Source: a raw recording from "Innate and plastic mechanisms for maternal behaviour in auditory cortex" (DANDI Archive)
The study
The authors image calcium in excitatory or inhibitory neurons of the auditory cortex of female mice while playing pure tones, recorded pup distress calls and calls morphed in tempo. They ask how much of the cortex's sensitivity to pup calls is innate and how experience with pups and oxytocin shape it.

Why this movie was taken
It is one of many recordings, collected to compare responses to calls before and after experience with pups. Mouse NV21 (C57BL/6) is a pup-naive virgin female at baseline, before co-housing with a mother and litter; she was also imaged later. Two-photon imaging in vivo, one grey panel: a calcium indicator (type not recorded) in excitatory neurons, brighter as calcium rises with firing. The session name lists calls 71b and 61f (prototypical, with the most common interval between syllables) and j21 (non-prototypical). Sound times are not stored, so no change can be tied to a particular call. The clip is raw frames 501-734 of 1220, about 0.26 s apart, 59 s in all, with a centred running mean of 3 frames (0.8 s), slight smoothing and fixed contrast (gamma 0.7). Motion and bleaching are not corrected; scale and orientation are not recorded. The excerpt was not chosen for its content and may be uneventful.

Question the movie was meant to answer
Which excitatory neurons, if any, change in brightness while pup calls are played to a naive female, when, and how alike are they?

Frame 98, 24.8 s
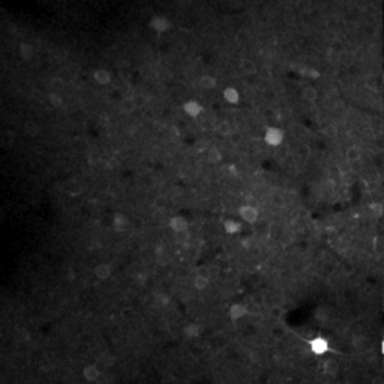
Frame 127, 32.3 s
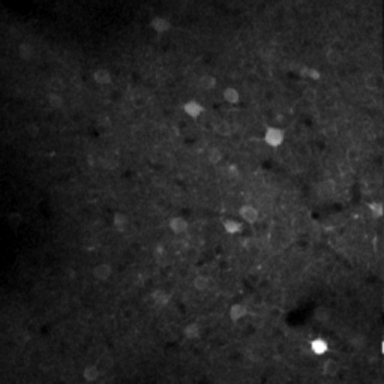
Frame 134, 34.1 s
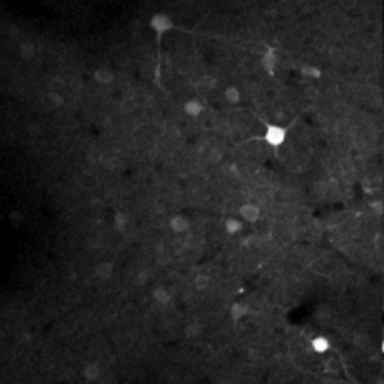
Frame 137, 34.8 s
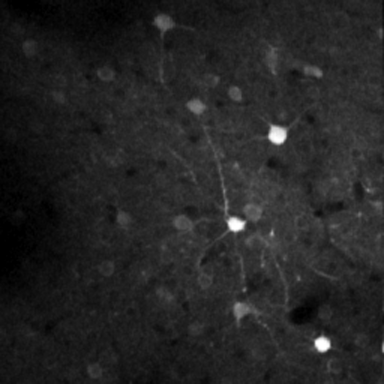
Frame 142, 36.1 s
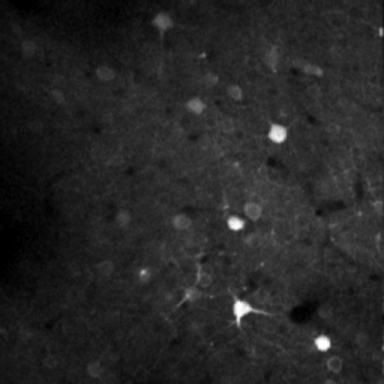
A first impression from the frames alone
One process of the upper neuron lights alone near 28.7 s and is absent from the cell's full bursts. Seen: near 28.7 s a long, curved process and a hot spot at the soma's edge brighten, while the other dendrites stay dark and the soma changes little. At 18.4, 41.0, 45.6 and 47.4 s the soma and its usual dendrites light strongly, but this process does not. By 30.2 s a small spot lights near its far end. The notes counted 28.7 s as firing of this cell; these frames fit either a branch-restricted dendritic event or another neuron's neurite passing the soma. Known: dendrites can generate local calcium spikes without somatic output. Inference: if the process belongs to this cell, it has separate input and does not follow somatic spikes, which would be a clear compartment dissociation. If not, the cell should be removed from the 28.7 s group.

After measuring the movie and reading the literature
A fibre beside a neuron flashes without it
A thin fibre that seems to sprout from one neuron in the mouse auditory cortex flashes by itself and stays dark when that neuron fires, so it more likely belongs to a second cell lying against it, though this was not proven.

The test that would settle whose fibre this is, a z-stack or a single-cell fill, cannot be run here. What can be shown is a dissociation in one cell and one fibre of one mouse.

Near 28.7 s a curved fibre to the right of the upper neuron, and a hot spot where they meet, brighten strongly while the cell's other dendrites do not. The fibre repeats this: one detection rule finds 7 events in two recordings of the same plane, one of them doubtful, and the down dendrite rises in none. Conversely, the fibre lights in 0 of 12 usable bursts of the cell, although the down dendrite does. In a later recording, of what is probably the same cell at another depth, it lights in 0 of 4. Chance alone could keep the two sets of events apart in time, since fewer than two overlaps were expected; the evidence is that bursts never fill the fibre.

The first reader was wrong on one point. In the reported event the soma did rise, starting two or three frames before the fibre with its usual ring pattern. That lead is barely longer than the smoothing window. The cell should not simply be struck from the 28.7 s group. In the other six fibre events the soma did not rise.

I favour a second cell lying against the neuron, at about 78%. A spiking soma should raise calcium in the first stretch of its own dendrite, since back-propagating spikes are a recognised source, and its other dendrites do fill. In the clearest fibre event the far soma rim stays level while the hot spot triples, giving a one-sided halo.

Several measurements go against this. The fibre looks joined to the soma, and in the later recording a tapering cone leads into it at rest. That is how a real dendrite would look, and is why I lowered my probability. The cone hardly brightens in bursts (0.5-1.8 SD), but its whole trace correlates with the soma at 0.74. In the main movie the hot spot also rises at times without the fibre; three such cases inspected look like small shifts of the bright soma edge. No owner was found, and the visible square neuron is unlikely because its burst does not light the fibre. An isolated dendrite keeps about 14%.

False transients from neighbouring dendrites are already described (PMC8815790), and only this instance is new. The practical point is that a region covering this neuron's right edge could mix two signals. Nothing can be said about pup calls, since sound times are not stored; the source paper could not be opened.

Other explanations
(a) Branch-restricted event in the cell's own dendrite, about 14%. For: continuity in two depths, including the resting cone. Against: somatic bursts fail to enter it in 0 of 12 plus 0 of 4 cases.
(b) The cell's own axon, about 2%. For: a thin process from a cone is also how an axon can look. Against: an axon should follow somatic spikes.
(c) Dendrite of the visible square neuron at (275,138), about 3%. For: a line from that cell lights in the same frames. Against: its strong burst at frames 130-136 shows its dendrites but not this process.
(d) Non-neuronal process along a vessel, about 2%. For: it runs beside a dark, vessel-like band. Against: expression is described as excitatory neurons and the flashes are seconds long. Not tested.
(e) Drift, noise or display effect, about 1%. Against: z up to 31, same shape in two recordings.

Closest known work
Nearest opened: PMC8815790 (TUnCaT, passages). Same: its Figure 1 shows false transients in a neuron's trace that come from a dendrite or neighbour, recognised because the active pixels do not match the neuron's shape. Left as new: only this one instance, followed over two recordings; no new principle.
PMC6974354 (passages opened): branch-specific activity is rare in layer 5 apical tufts in vivo and soma-dendrite coupling is strong. Differs: visual cortex, tufts, known continuity.
PMC6664352 (review, passages opened): apparent branch-specific signals may be wider events; back-propagating spikes are a source of dendritic calcium.
PMC10153397 (CA3 apical and basal dendrites, abstract only): compares dendrites and soma directly.
Gauthier et al. 2018, on false transients, is known here only as cited in PMC8815790; a search did not find it.

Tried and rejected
- Circular-shift test of timing: 0 of 4 and 0 of 3 process events fall within 4 frames of an own burst, but about 0.8 and 1.0 would be expected by chance. The timings fit independence; they do not show avoidance. The 0-of-12 result carries the argument, not this.
- Local NMF: its process component was mixed with other cells; not used.
- Correlation map: several distant structures light at frames 112-114, one shared population moment; it does not identify an owner.
- My first hand-picked own bursts were replaced by one rule for both movies. Several are weak for the soma (main 186; rec_15980750 22, 169, 194), because the ring is near ceiling or baseline was still high.
- rec_15980750 frame 203 is a weaker soma null, with 32% of ring pixels near ceiling (frame 203-204).
- rec_15980755: 5 frames (112-116) differ in focus or motion, touching the first burst; the other three bursts do not overlap them.

